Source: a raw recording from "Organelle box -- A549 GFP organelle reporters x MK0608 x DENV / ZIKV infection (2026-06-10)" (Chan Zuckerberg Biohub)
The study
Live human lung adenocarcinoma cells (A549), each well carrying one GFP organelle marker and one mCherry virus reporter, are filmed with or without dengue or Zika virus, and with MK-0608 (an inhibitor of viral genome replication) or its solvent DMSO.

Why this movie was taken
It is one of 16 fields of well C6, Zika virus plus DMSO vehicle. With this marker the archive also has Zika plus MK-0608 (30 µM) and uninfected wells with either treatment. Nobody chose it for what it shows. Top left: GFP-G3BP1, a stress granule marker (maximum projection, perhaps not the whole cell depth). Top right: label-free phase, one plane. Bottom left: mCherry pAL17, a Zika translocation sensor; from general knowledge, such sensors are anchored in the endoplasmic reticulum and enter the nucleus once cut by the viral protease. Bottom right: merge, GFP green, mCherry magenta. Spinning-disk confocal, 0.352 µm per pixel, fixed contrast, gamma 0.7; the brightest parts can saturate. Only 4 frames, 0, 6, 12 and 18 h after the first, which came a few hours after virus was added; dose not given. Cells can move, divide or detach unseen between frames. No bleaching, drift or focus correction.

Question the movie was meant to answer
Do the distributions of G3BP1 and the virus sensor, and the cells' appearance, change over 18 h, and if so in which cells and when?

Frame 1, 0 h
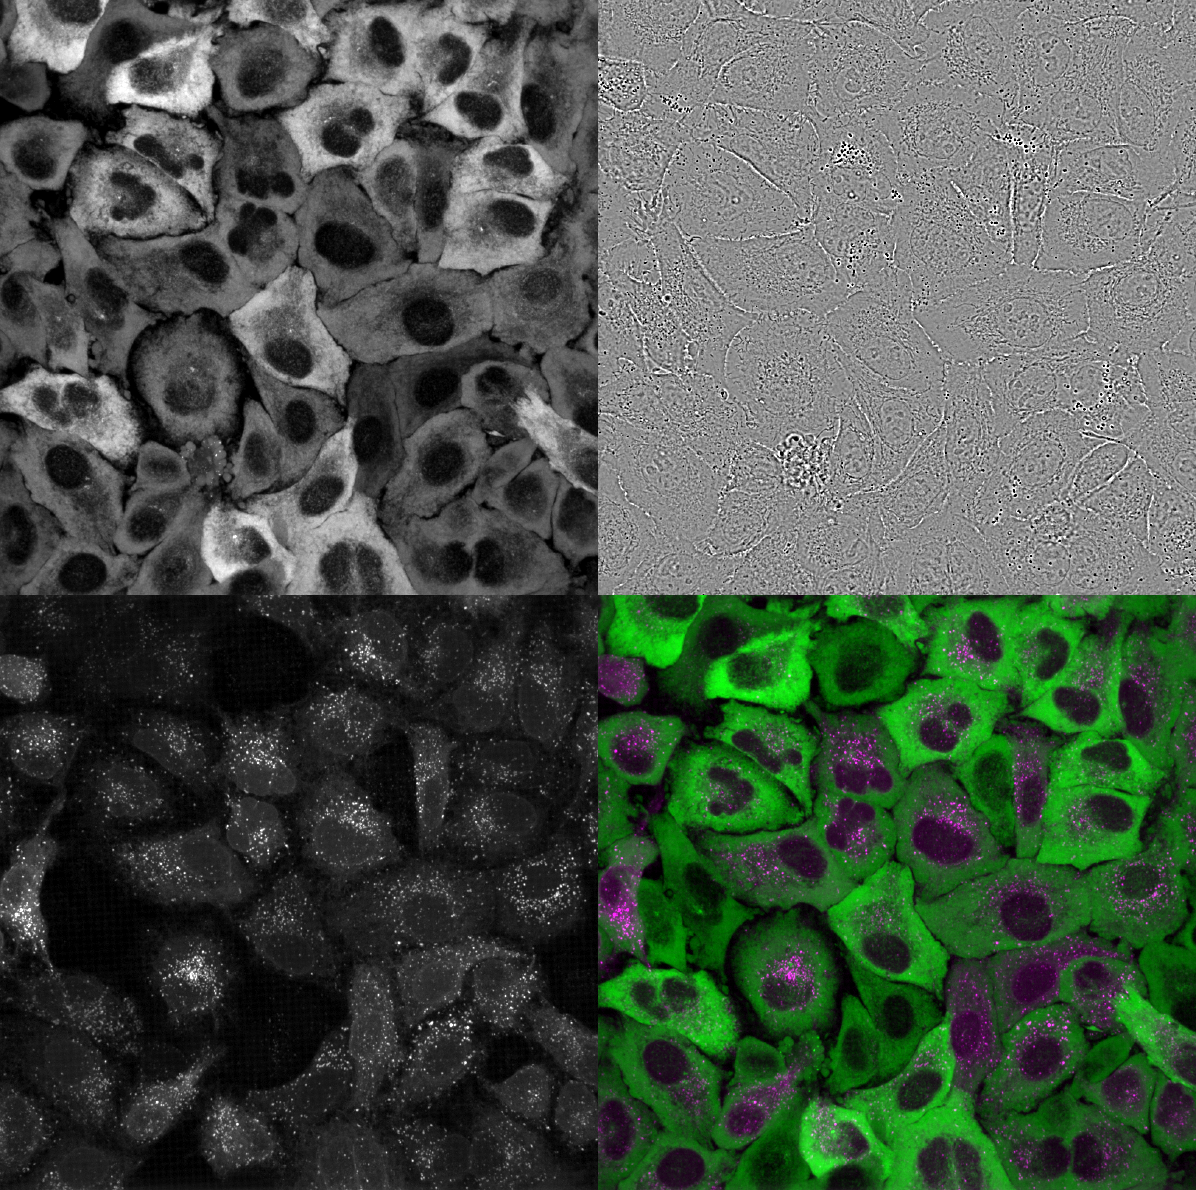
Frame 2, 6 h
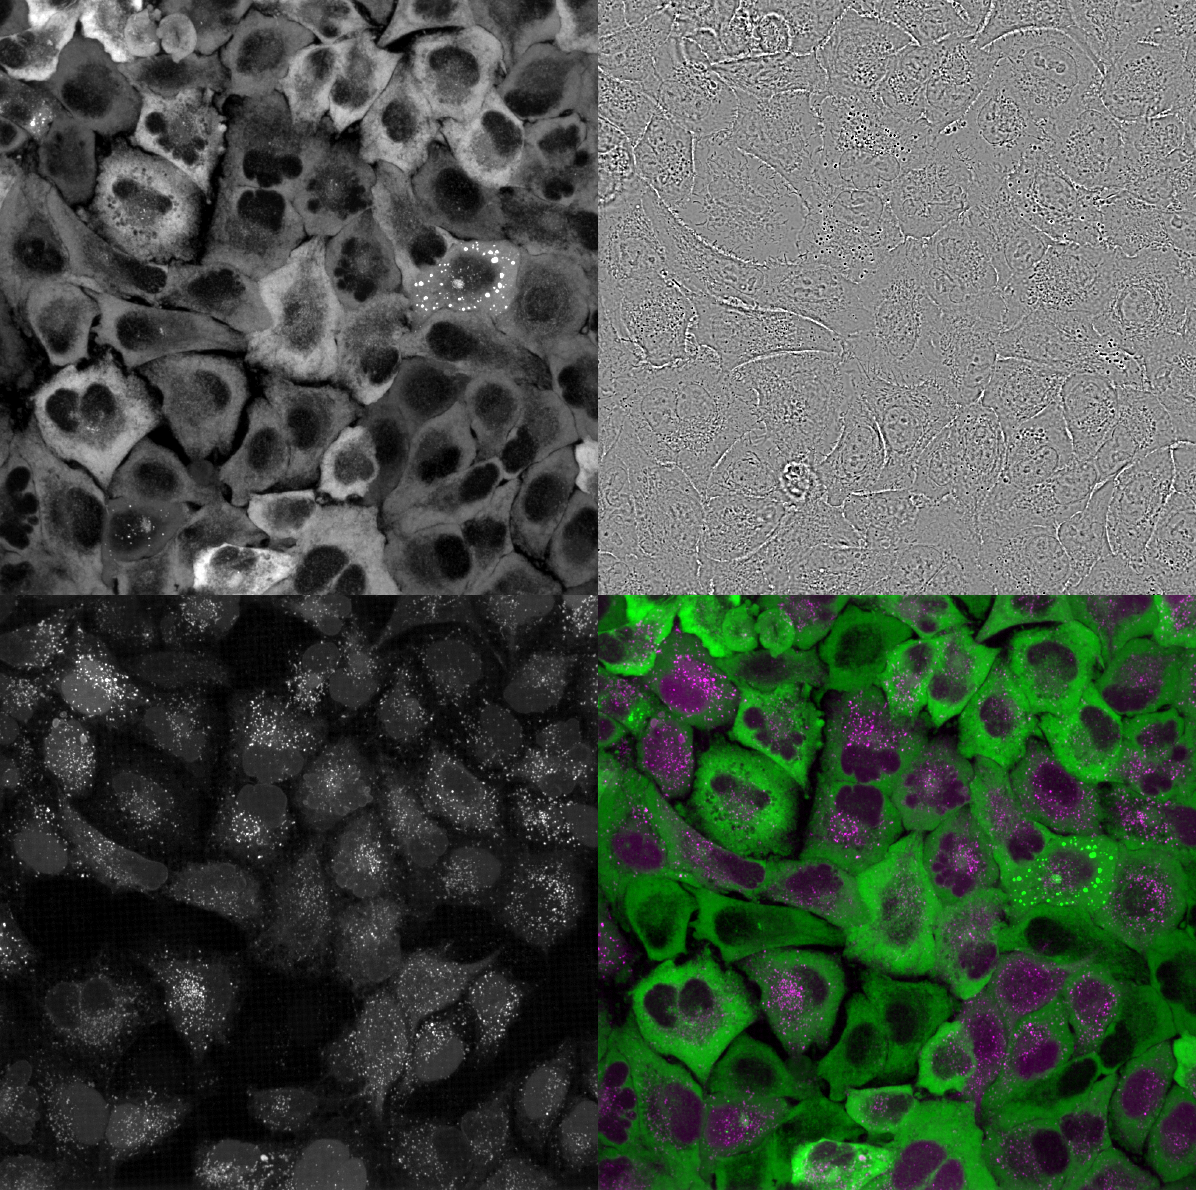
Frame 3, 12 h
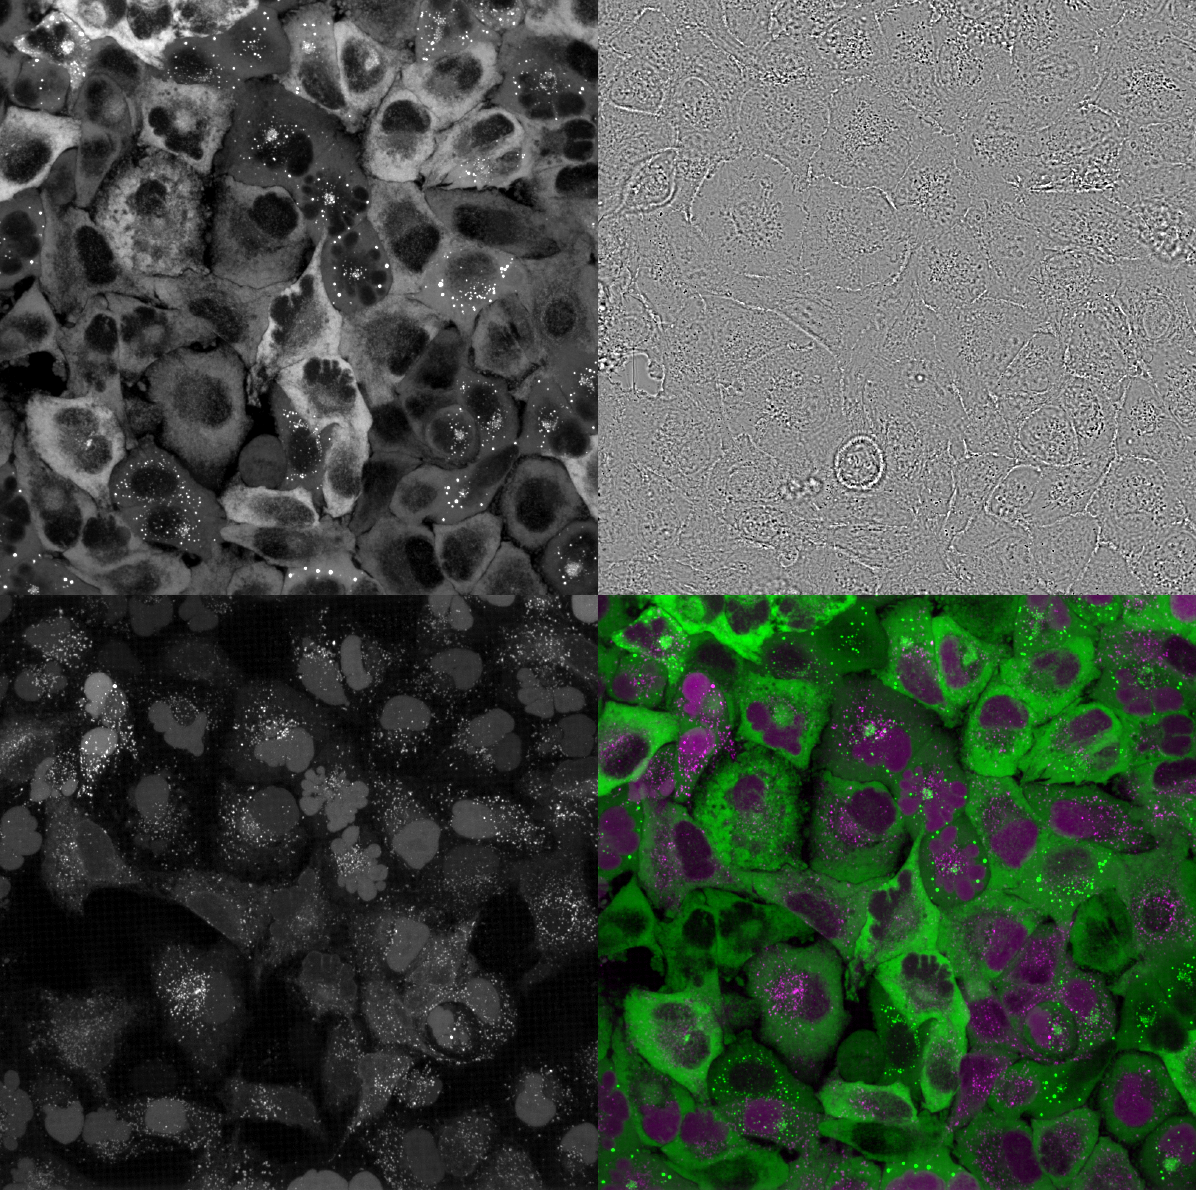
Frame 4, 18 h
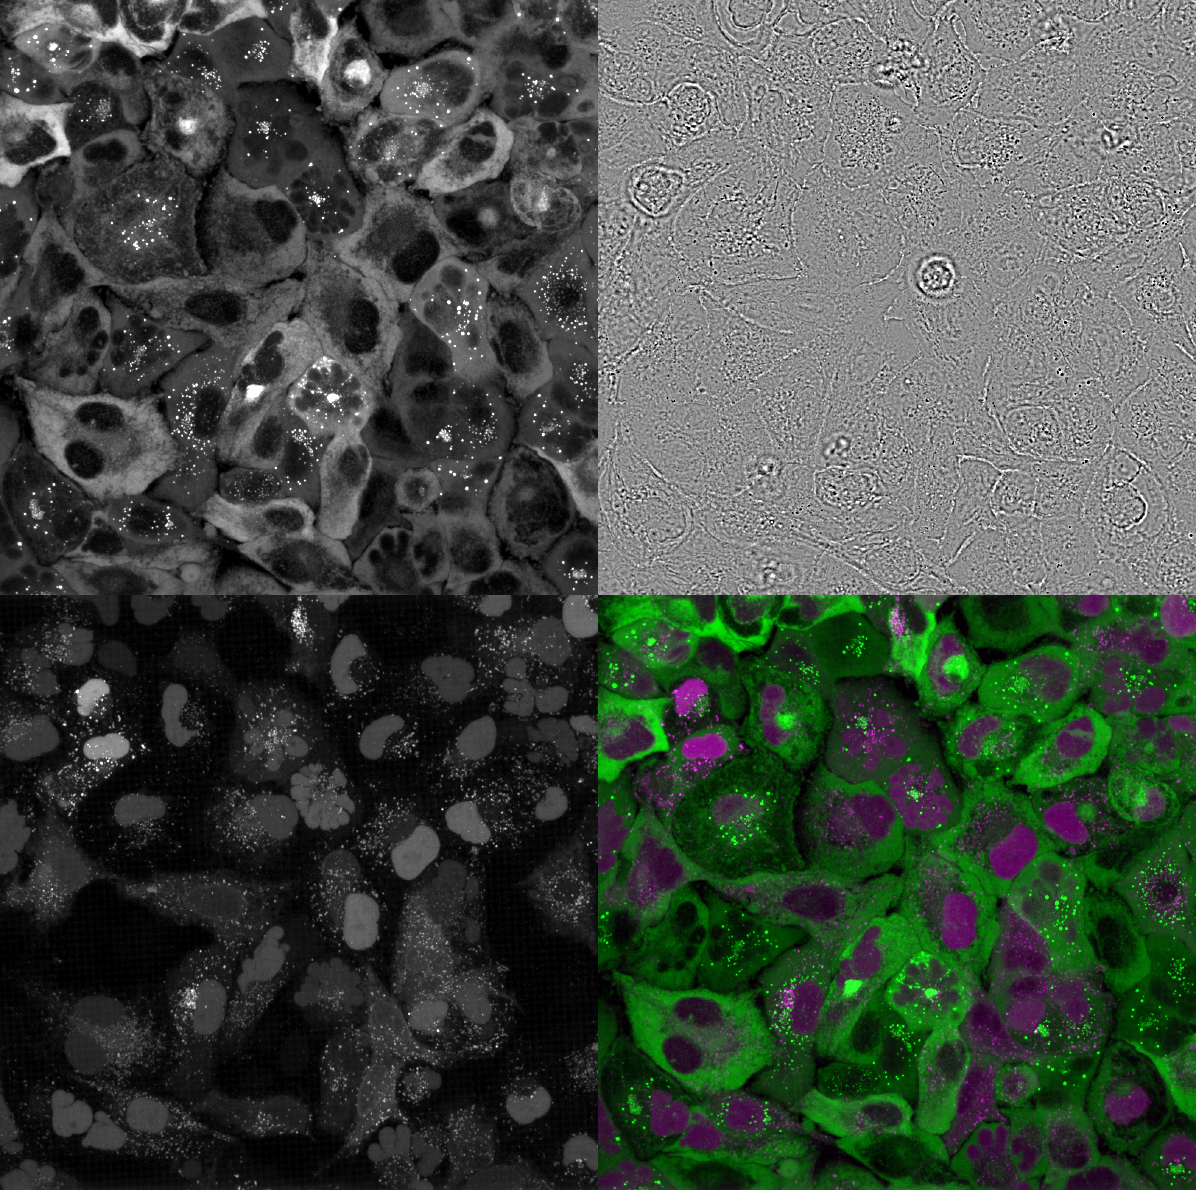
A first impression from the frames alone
G3BP1 gathers as a rounded perinuclear body in the hollow of bent, sensor-positive nuclei. Frames: a few such patches appear at 12 h, and at 18 h they are larger, brighter and more numerous. One pale, smooth patch is almost encircled by its nucleus, unlike discrete punctate granules. My notes record clear nuclear sensor in these cells and no such bodies in the uninfected or drug-treated fields inspected. Known: Zika gathers ER and replication vesicles beside the nucleus near the microtubule-organising centre (PMC13517270, PMC13288479), and Zika capsid co-precipitates with G3BP1 (PMC6613768). Inference: G3BP1 is recruited to, or excluded cytosol is replaced by, a viral compartment that also indents the nucleus. A thicker cytoplasmic pocket in a maximum projection, or an ordinary aggresome, could look similar.

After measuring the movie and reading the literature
Stress-granule protein pools beside nuclei in Zika-infected cells
In 13 cells across three overlapping-or-neighbouring fields of one Zika-infected well, a tagged stress-granule protein, G3BP1, formed one bright patch beside the nucleus by the last frame, and no comparably bright patch was scored in two uninfected fields and one drug-treated field.

The tests that would name this structure cannot be run here: there is no viral RNA, ER or centrosome marker and no free GFP. What follows separates what is seen from what is inferred.

G3BP1 is normally spread through the cytoplasm and gathers into small granules when translation is blocked. Seen: by 18 h five cells of this Zika-infected field hold one bright patch of G3BP1 beside the nucleus, and two other fields of the same well hold three and five. When 96 shuffled candidates from six movies were scored with their origin hidden, 13 of 48 infected crops qualified, against 1 of 32 uninfected (a tiny faint spot) and 0 of 16 with the replication inhibitor MK-0608. Granules betray infection, so the blinding was imperfect. Automated counts alone were not specific, and a measure of the nuclear hollow found no clean difference, though it missed most visible patches.

The patches are late: none scored at 0 or 6 h, four faint ones at 12 h, in a smaller candidate set. In 4 of 4 cells followed, the core brightened by 1.6- to 2.3-fold from 12 to 18 h. Surrounding cytoplasm dimmed, but the whole main field dimmed by about 15 %, so redistribution is only partly supported.

The first reader's nuclear claim needs narrowing. Two of 13 nuclei are clear crescents; others are notched, lobed or almost oval, and lobed nuclei are common without virus. That the patch pushes the nucleus in is untested. Tight clusters of discrete granules occupy the same site in 8 of 48 infected crops, their texture overlaps that of the patches, and two main-movie patches are largely saturated. Maximum projection and downsizing could have merged granules at different depths into some patches; the pale, even ones make that unlikely for all 13.

Inferred: G3BP1 collects in or at the core of the compartment that Zika builds around the centrosome, which is reported to make the nucleus bean-shaped and in A549 behaves like an aggresome. The nearest paper, PMC6613768, already shows G3BP1 overlapping viral double-stranded RNA in fixed Huh7 cells. Left as new is the growth of one patch in live A549. Another group saw no G3BP1 enrichment in Zika replication organelles in RNase L-deficient A549; tag-driven aggregation could explain the difference.

MK-0608 cells show nuclear sensor without a patch, but this is one field and weaker infection explains it equally. All infected fields share one well and four time points. The patch is real; its cause is open.

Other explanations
1. Ordinary stress granules packed at the cell centre and merged by projection and downsizing (about 24 %). For: same site, overlapping texture, two saturated bodies, granules elsewhere in some of the same cells. Against: pale (486,217), large (359,72) and C6_14 (230,530) are fairly even (CV 0.11-0.14).
2. Aggresome holding GFP-tagged G3BP1, perhaps a tag or over-expression effect, without a direct viral role (about 13 %). Not separable here; ZIKV replication clusters are themselves aggresome-like.
3. Thicker cytosol or rounding in a maximum projection (about 6 %). For: no free GFP; some body cells look rounded. Against: juxtanuclear zone usually dimmer than the rim in uninfected cells by eye; contrast several-fold in most.
4. Dying cells (about 2 %). Some body cells look rounded or vacuolated in phase, several are spread.

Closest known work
NEAREST: PMC6613768 (opened): fixed Huh7, ZIKV; G3BP1 goes from diffuse to strong co-localisation with dsRNA, some with NS5, and with envelope; present in replication-complex fractions. Left as new: live A549, growth over hours, one large patch, and absence in the MK-0608 field. Its Figs 5A and 6 may show similar patches; figures not viewed.
PMC8699624 (opened): toroidal ZIKV viroplasm, centrosome in its core, nucleus concave and bean-like. Same place, shape and timing; no G3BP1 in the passages returned.
PMC13288479 (opened): WNV and ZIKV vesicles cluster as an aggresome with vimentin cage in A549; G3BP1 used to score WNV stress granules (Fig. 2J).
PMC10830107 (opened): ZIKV/WNV in RNase L-knockout A549; G3BP1 forms canonical granules and is not enriched in replication organelles: the opposite result.
PMC13517270 (opened): NS3 drives a compartment-like structure; no G3BP match; notes that the discrete toroid is consistent only with strain MR766.
PMC10754076 (opened): live convergence of ER clusters; no G3BP passage returned.

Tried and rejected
Reported because they did not support, or only weakly support, the reading.
- Local-contrast peaks: non-specific; picked cusps between nuclei.
- Round-dome prominence: 51-56 infected against 26-27 others at 18 h with disk 3, x1.35; with disk 4, 53-58 against 28-38; at the lower x1.2 threshold conditions overlap more. Most domes were not bodies.
- All-sides contrast: score >2.8 at 18 h gave main 7, C6_14 4, C6_1 6, other fields 0; only 11 of these 17 were scored as bodies. At lower thresholds (1.1-1.3) conditions overlap heavily. Hence hidden-identity scoring of the top 16 per movie; blinding is imperfect because granules betray infection.
- Nuclear-hollow G3BP1 over rim: medians at 18 h 0.75, 0.78, 0.64 infected; 0.56, 0.64 uninfected; 0.54 MK-0608. Hollows >1.3: 1, 5, 2; 2, 1; 1. Infected fields were already 0.68-0.78 at 0 h. No clean difference, but it did not pick out most visible bodies, so its null is uninformative. The reader's refuting test, equal frequency in uninfected bent nuclei, is therefore only covered by eye and candidate scoring.
- Bodies versus dispersed granules in the same cell: 9-59 against 17-56 granules nearby, overlapping and including neighbours.
- Sensor puncta lower in the body than its shell in most cells, but not in every one, and few pixels; not claimed.

